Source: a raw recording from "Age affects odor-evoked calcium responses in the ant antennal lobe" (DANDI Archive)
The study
The authors image calcium in the antennal lobe of living clonal raider ants (Ooceraea biroi) given five general odorants or two alarm pheromones at 3% or 48%, or paraffin oil solvent, and ask whether odour coding differs between ants about two weeks and two months old.

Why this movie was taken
It is one of many trials collected for that comparison, not chosen for what it shows. A 15-day-old worker (clonal line B) receives 3% ethanol, a general odorant, triggered from 2.4 to 7.4 s. GCaMP6s reports calcium in Orco-positive olfactory sensory axons in the glomeruli. Right antennal lobe by two-photon; up is lateral, right is anterior. Top row: mean of 4 planes 25-70 µm deep; bottom row: mean of 4 planes 85-130 µm deep. Left: fluorescence; right: change from the mean of the first 3 volumes (dark grey none, brighter a rise, black a fall). 40 volumes, 1.21 s apart, 0 to 47.18 s; 0.385 µm per pixel. Only 8 of 33 planes are used, so other glomeruli are missed. Frames are aligned in x and y only: depth shifts can cause flicker or lobe-wide mottling, and bleaching slow dimming. Contrast differs between rows.

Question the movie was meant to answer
Does calcium in the glomeruli change around the ethanol pulse, and if so where, when and for how long, as distinct from motion or bleaching?

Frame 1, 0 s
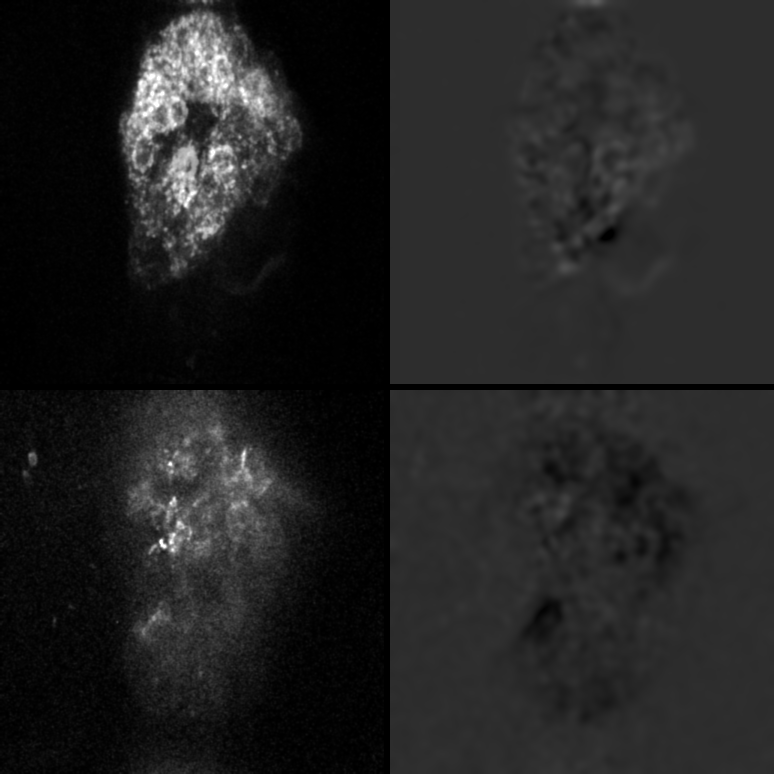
Olfactory sensory neurons in the ant's antenna send their axons into the antennal lobe, where axons sharing a receptor type generally converge on the same glomerulus and synapse with projection neurons and local interneurons. Odorants open receptor-Orco channels and the neurons fire; calcium then enters their terminals, drives transmitter release and brightens GCaMP6s. The signal therefore reports the lobe's sensory input, not its output. Clonal raider ants have roughly 500 glomeruli, so a general odorant at 3% might recruit only a few, and this trial asks whether ethanol does.

The lobe is now at rest, 2.4 s before the trigger. In the shallow planes, Orco axons pack the neuropil, and several glomeruli stand out as bright rims around dimmer cores, as expected if terminals concentrate in the outer layer. The deep planes show sparser, hazier terminals and bright, thread-like structures that are probably axon bundles. Resting brightness mixes sensor amount with calcium, so bright glomeruli need not be active.

The shallow lobe sits near baseline apart from a small dark spot at its medial edge, but much of the deep neuropil is below it: a medial-posterior patch most sharply, and the anterior and lateral terminals more diffusely, by 7-10%. Such a broad deficit before any odour suggests a depth shift more than the silence of one receptor type. The third baseline volume coincides with the trigger, so a very early odour response would be partly subtracted.

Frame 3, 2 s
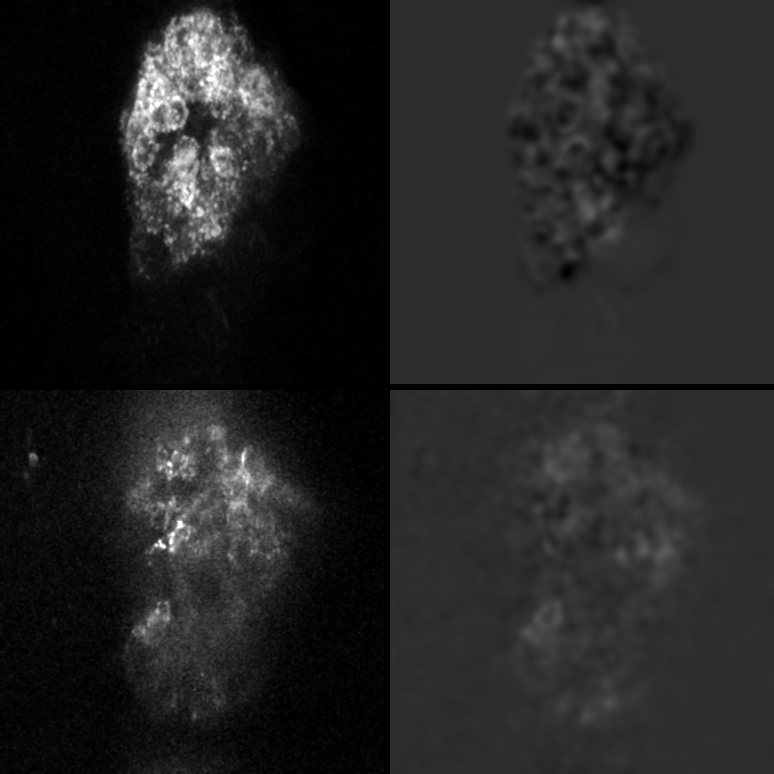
The sensory terminals show no clear ethanol response yet. This volume falls at the trigger, and odour must still reach the antenna, bind receptors and drive spikes before calcium can build up in the axons.

The changes look more like tissue moving through the focal planes. The deep medial-posterior patch resolves into a ringed glomerulus, having already returned to about baseline at 1 s, before the trigger, and it now rises about 9% above it. The anterior deep neuropil and two adjoining areas at the lateral end of the deep lobe rise by a similar amount in the same step, so no one receptor type stands out. Across the shallow planes glomerular outlines change, small rises and falls intermingle, and the anterior edge dims. A thin fibre beside the lobe also fades from view. Such mixed, lobe-wide change is hard to explain by selective receptor activation, though spontaneous calcium activity in the ringed glomerulus remains possible.

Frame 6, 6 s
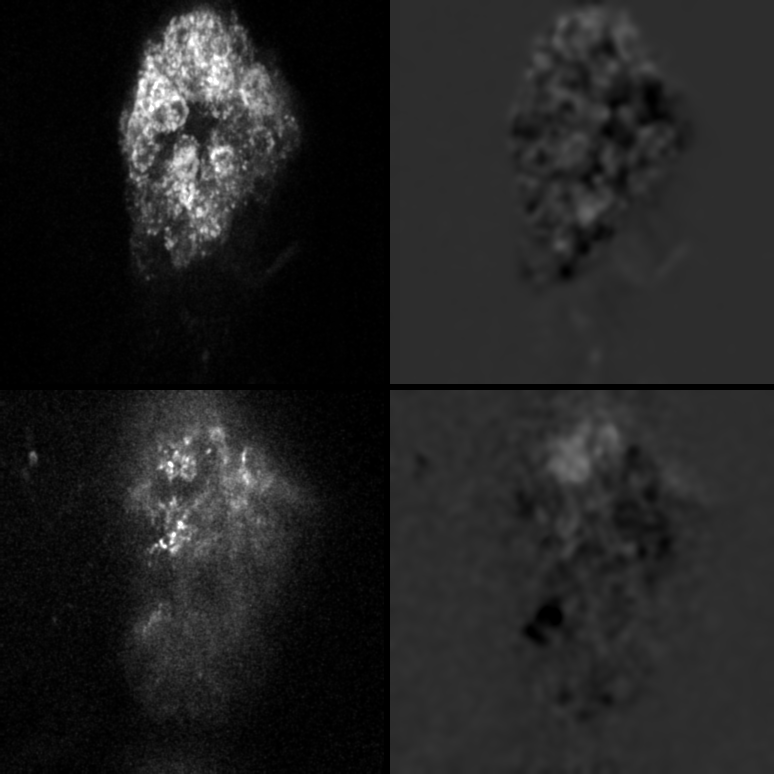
A small group of sensory terminals at the lateral end of the deep lobe is the first plausible ethanol response. At 4 s it does not stand alone: most of the deep neuropil brightens, the anterior axon-like strand and the ringed glomerulus's lateral rim about as much as the two adjoining lateral areas, each roughly glomerulus-sized. By 5 and 6 s only the lateral pair stays raised, the posterior one by about 30%, while the surrounding deep neuropil falls below baseline. Sustained, local calcium entry would fit axons of one or a few receptor types firing while odour is present, with GCaMP6s smoothing individual spikes.

Movement remains a rival explanation, because the lateral rise began with a similar rise across the deep lobe in the volume at the trigger, and a fibre comes into view beside the shallow lobe by 6 s. The ringed medial-posterior glomerulus drops well below baseline from 5 s, resembling its state at 0 s, so it probably left the focal planes again; odour-driven suppression of its axons is less likely. A thin rim at the shallow lobe's lateral edge brightens by up to about 20%, as a shifting boundary would, and the shallow glomeruli still show only mixed rises and falls. Whether the lateral signal decays after the pulse will be the better test.

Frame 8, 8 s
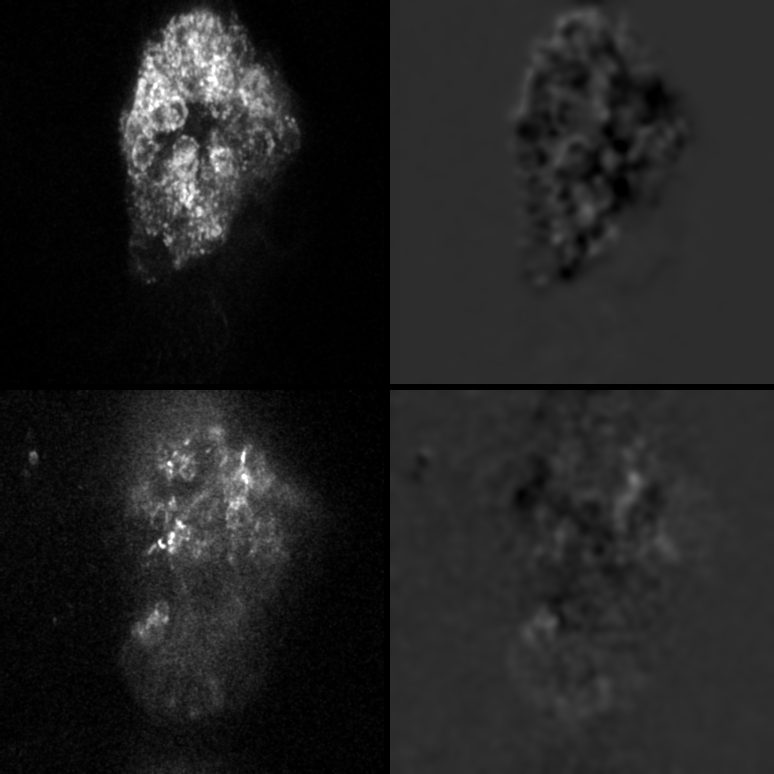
The candidate ethanol response in the lateral deep terminals fades, but its timing does not cleanly match odour withdrawal. Both patches are already much weaker at 7 s, about when the trigger ends, and are near baseline by 8 s. Once firing stops, calcium is pumped from the terminals and GCaMP6s releases it over roughly a second or more, so this loss is possible for a modest response, particularly if the receptor neurons had begun to adapt.

Movement now looks at least as likely. As the lateral signal falls, the ringed medial-posterior glomerulus returns from far below baseline to slightly above it, an anterior axon-like strand brightens, and the fibre beside the shallow lobe disappears. The lobe has probably shifted in depth again, exchanging the terminals being sampled. A rebound of ringed-glomerulus axons from odour suppression is possible but does not explain the other changes. Shallow glomeruli still show only mixed changes, so recruitment by ethanol remains unproven.

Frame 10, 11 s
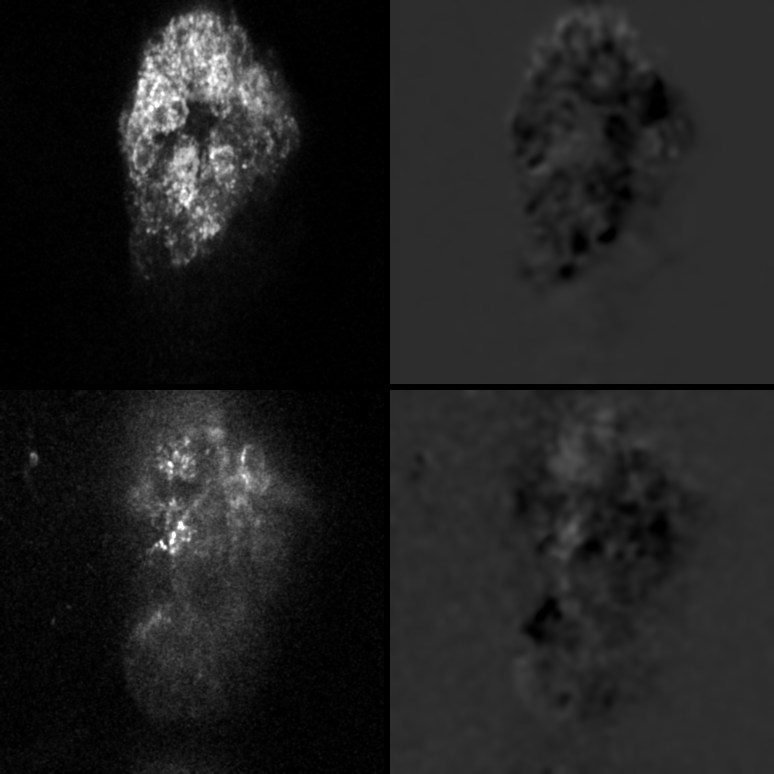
The deep lateral terminals brighten weakly again after the ethanol pulse has ended, which is a mild argument against an odour response. Mainly the posterior patch rises, from near baseline at 8 s to about 10% above it at 10 and 11 s, a third of its level at 5 s and more than 2 s after the trigger closed; the anterior patch barely changes. Lingering odour or a delayed offset response could reactivate these axons, but the rise again accompanies loss of the ringed medial-posterior glomerulus, which falls slightly below baseline at 10 s and far below at 11 s. A similar pairing occurred at 5 to 6 s.

Tissue movement, perhaps from the ant's muscles or haemolymph pumping, explains this recurrence more simply. Fibres beside the shallow lobe appear at 10 s and vanish by 11 s, while anterior deep neuropil darkens. Shallow and deep changes are not in step, so the tissue probably deforms or moves during each volume. Shallow glomeruli show no distinct, sustained calcium rise.

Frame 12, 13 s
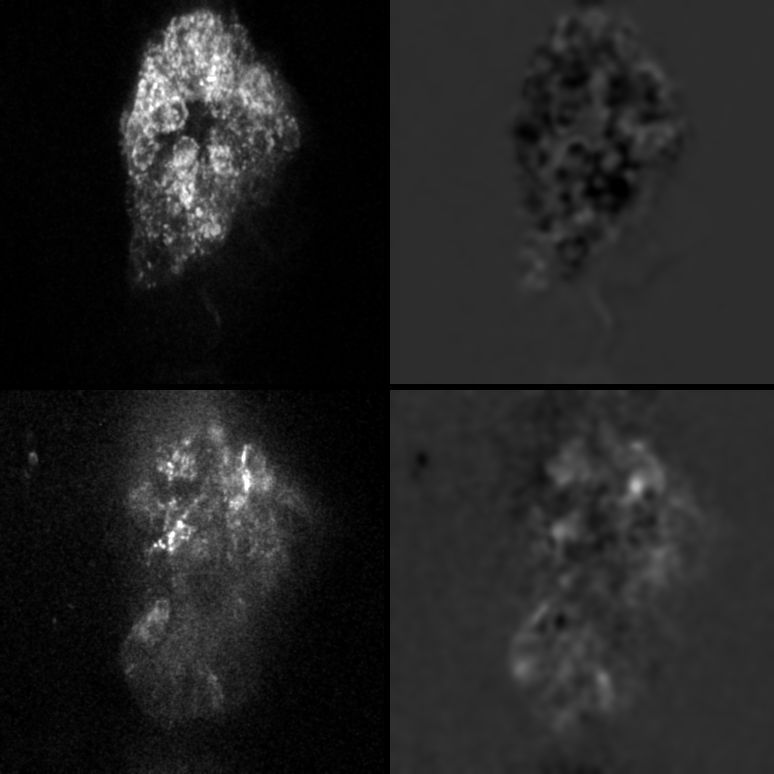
The Orco axon terminals still show no convincing late ethanol response; the deep lobe appears to be moving back into another position about 5 s after the trigger closed. The ringed medial-posterior glomerulus is only partly visible at 12 s, but by 13 s its outline is restored and its signal is near baseline, apart from small dark spots. An anterior axon-like strand brightens at 12 and 13 s, as it did when this glomerulus returned around 8 s, and new filaments and edges emerge in the medial deep tissue. Anatomy reappearing together fits a depth shift better than firing by one receptor type.

One lateral deep patch remains modestly raised at 13 s, so its pairing with loss of the ringed glomerulus is less strict than I suggested. Lingering activity there remains possible. Shallow terminals dim broadly at 12 s, then become mottled as the anterior edge recovers and a medial fibre sharpens, too quickly and unevenly for bleaching alone.

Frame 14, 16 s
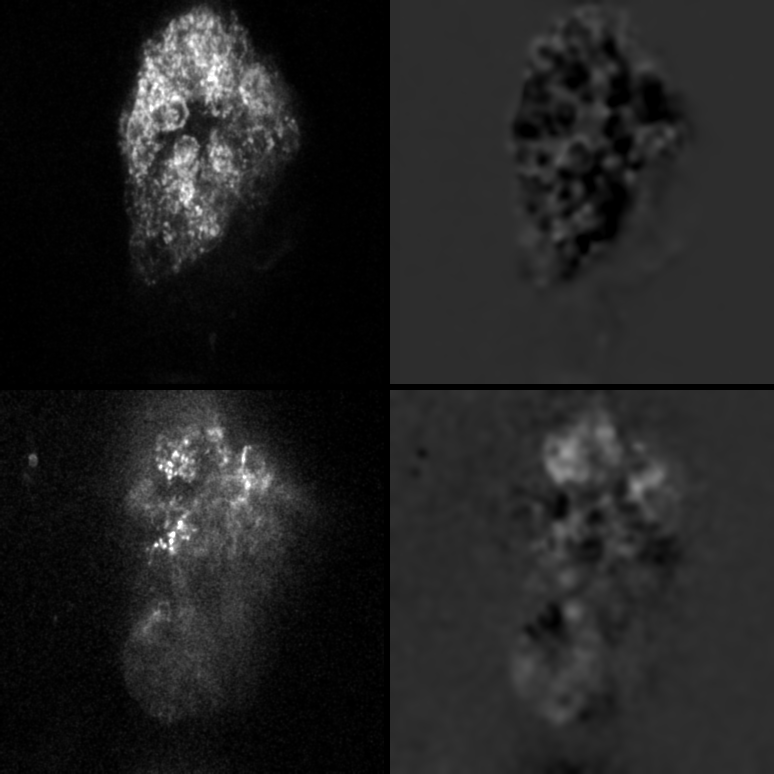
The lateral deep terminals brighten for a third time, about 8 s after the trigger closed, and at least as strongly as during the pulse, so their signal fits ethanol poorly. The posterior patch is modestly raised at 13 and 15 s; by 16 s it is nearly 40% above baseline and its anterior neighbour nearly 20%, and more of a rounded, glomerulus-like outline with bright terminals comes into view. Over the same 1.2 s, the ringed medial-posterior glomerulus goes from nearly whole to mostly its lateral rim, and its interior falls below baseline.

This glomerulus was also lost at 5-6 and 11 s, and dim at 0 s, suggesting an interval of about 5 s that began before odour. Rhythmic haemolymph pumping or muscle contraction could move the lobe this way, although sampling every 1.21 s could make a faster rhythm look slow. Spontaneous firing in the lateral axons cannot be excluded.

Shallow terminals dim further, especially anteriorly, again favouring movement, perhaps with some bleaching.

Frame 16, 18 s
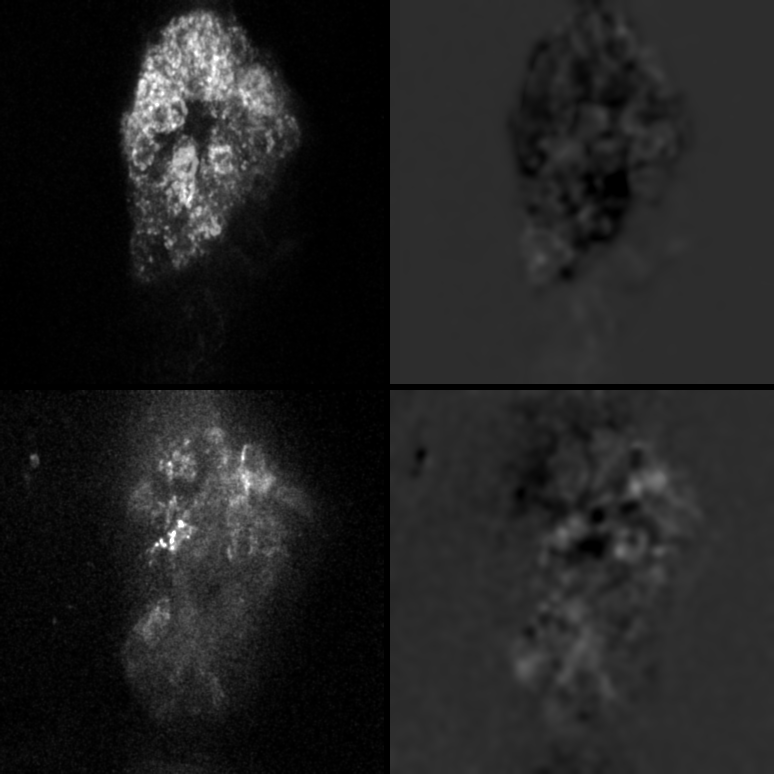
The deep lobe appears to return to its other position, about 11 s after the ethanol trigger closed, so the lateral terminals again look displaced rather than activated by odour. Their two patches stay raised at 17 s, then fall to about baseline by 18 s, and fewer bright terminals remain visible in that glomerulus. In the same single step the ringed medial-posterior glomerulus goes from a partial rim to an almost complete outline, and branching filaments reappear in the medial deep tissue, as at 13 s. The ringed glomerulus also recovered around 8 and 13 s, so this repeat strengthens the roughly 5 s apparent cycle, whose source is still a guess.

The shallow terminals lose contrast rather than recover between 17 and 18 s: bright and dark spots both flatten, the posterior side dims to about 10% below baseline and only the anterior side brightens slightly, while one anterior-medial area stays well below baseline. Opposite changes on the two sides suggest a tilt or shift, not bleaching. No glomerulus shows a distinct late calcium response.

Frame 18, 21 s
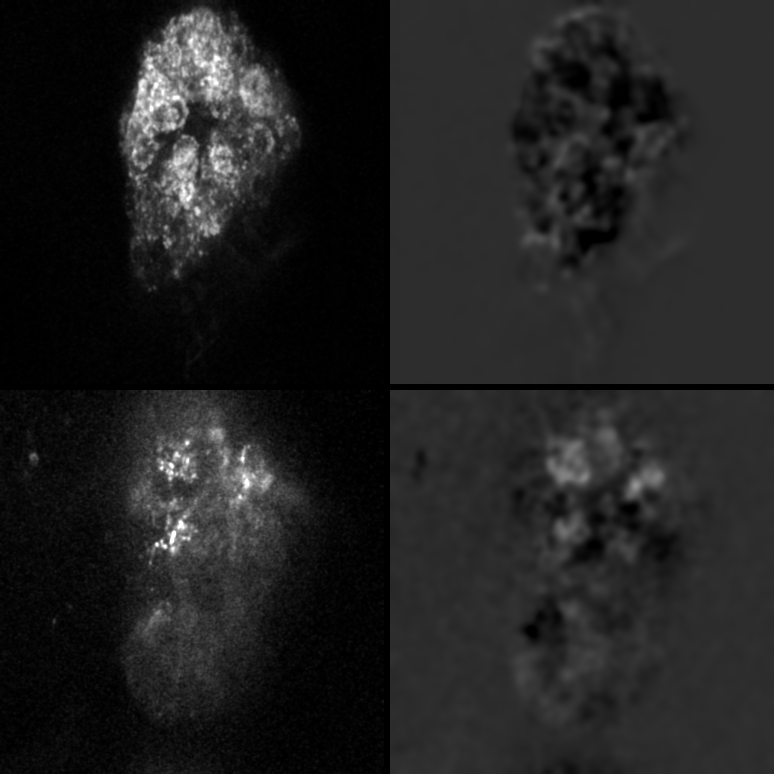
The lateral deep terminals rise for a fourth time, 12-13 s after the ethanol trigger closed, extending the roughly 5 s recurrence that is easier to explain by lobe movement than by odour. Both patches are above baseline by 19 s and stay raised at 21 s, when the posterior one resolves into a cluster of bright terminals. The ringed medial-posterior glomerulus is still outlined at 19 s, then shrinks to a faint streak well below baseline at 21 s.

This one-volume lag shows that the two regions do not simply swap places in rigid motion. The lobe probably tilts or deforms, though independent spontaneous firing in the lateral axons remains possible. The anterior strand also stays bright after the ringed glomerulus goes, so its link to that glomerulus's return is looser than I suggested; slow drift or sustained calcium could hold it up.

Shallow terminals darken patchily, most clearly anteriorly by 21 s, while new glomerular rims emerge and a medial fibre comes and goes, again favouring movement.

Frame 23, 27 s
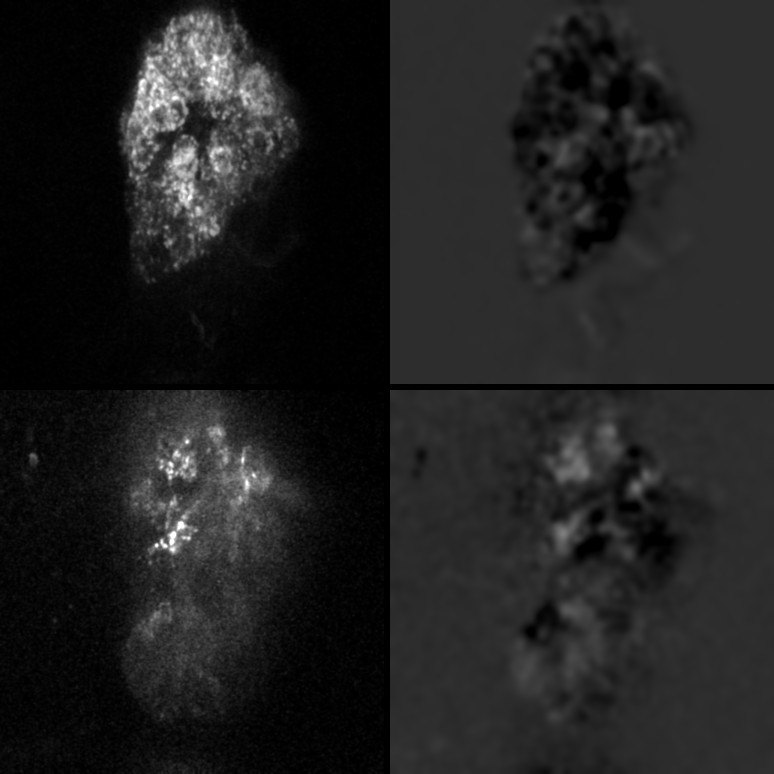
The deep lobe seems to be settling into a new position, with a weaker repeat of its cycle on top, and still nothing ties this to ethanol 14-19 s after the trigger closed. The ringed medial-posterior glomerulus stays well below baseline through 23 s, returns almost to baseline at 24 s, then darkens again by 25 s. That return falls about when the roughly 5 s rhythm predicts. The lateral terminals only weaken at 24 s and stay raised through 27 s, whereas at 8 and 18 s they fell to about baseline.

My picture of a lobe alternating between two positions was therefore too simple. Slow drift probably now adds to a smaller or differently tilted movement: anterior deep neuropil sinks to about 16% below baseline by 27 s as the lateral terminals persist. Persistent spontaneous calcium in the lateral axons remains possible.

Shallow terminals mostly stay below baseline. At 25 s their mottling flattens, as at 18 s, but their mean does not recover, and they darken further by 27 s; movement plausibly accounts for the changing contrast, over underlying bleaching or drift.

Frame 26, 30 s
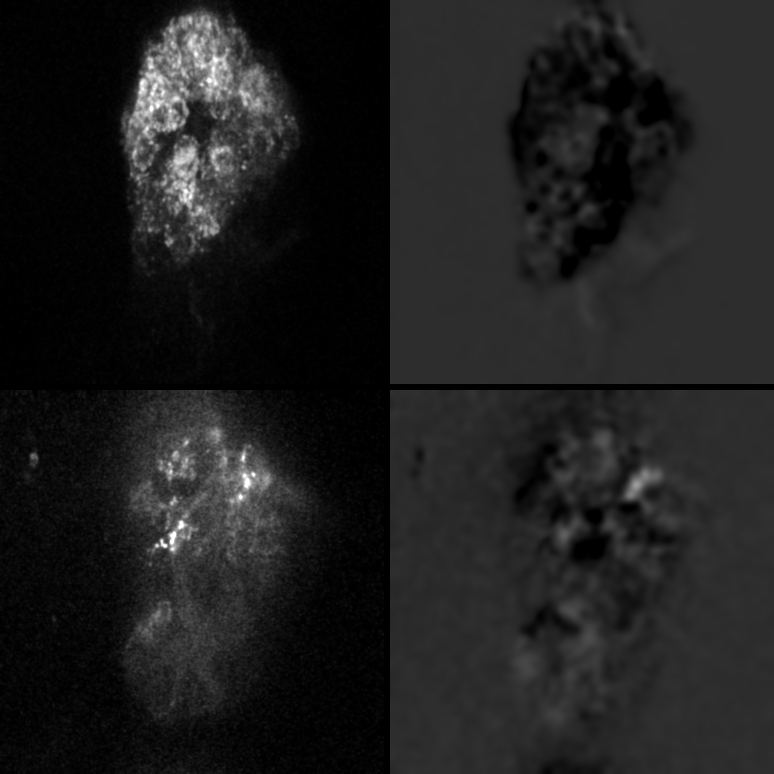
The deep lobe makes another large swing, about 20-23 s after the ethanol trigger closed, and the lateral terminals again behave like tissue passing through the sampled planes. Their two patches strengthen at 28 s and almost join into one rounded, glomerulus-like outline by 29 s, while the ringed medial-posterior glomerulus stays far below baseline. By 30 s the lateral signal is at most slightly raised and its posterior border is below baseline. In that same step the ringed glomerulus partly recovers, filaments reappear in medial deep tissue and the anterior strand brightens.

GCaMP6s could lose some signal in 1.2 s if firing stopped, but that would not explain these other structures returning together. The lateral terminals fell in the same way at 18 s, two of their cycles earlier at about 6 s each, probably over slower drift.

Shallow terminals dim across the whole lobe at 30 s, to about 14% below baseline on average, most along the posterior edge, which matches the dark posterior border in the deep planes and suggests a shared shift. No glomerulus shows a distinct rise.

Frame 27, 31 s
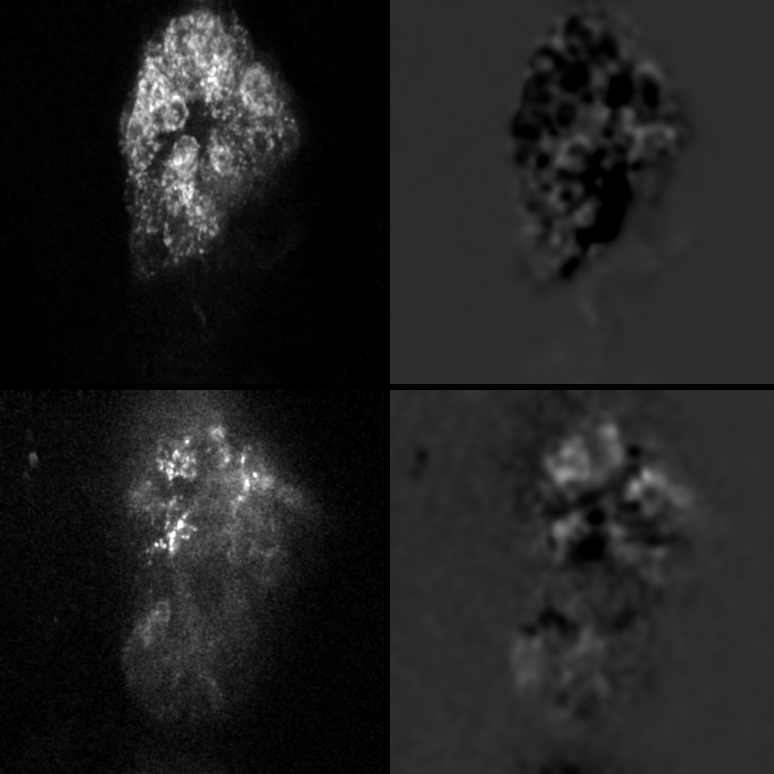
The lateral deep terminals brighten again, about 24 s after the ethanol trigger closed, and the simplest reading is still lobe movement, not odour-driven calcium entry. The posterior patch goes from baseline at 30 s to nearly 30% above it in one volume, as a cluster of bright terminals, and its anterior neighbour rises with it. This time the ringed medial-posterior glomerulus does not leave: its outline sharpens and its signal continues to recover, although a dark border remains on its lateral side. Lateral and ringed terminals now rise together, so their earlier opposition was not a fixed exchange; the lobe probably tilts or deforms.

The anterior strand spreads into a broader patch with haze toward the anterior edge, as if a different part of those axons is now being sampled, and a curved filament becomes visible in medial deep tissue. The shallow lobe recovers partly from its 30 s dimming, unevenly: many small dark spots persist laterally while anterior terminals rise above baseline. Such opposite changes do not fit bleaching alone. Spontaneous firing in the lateral axons still cannot be excluded.

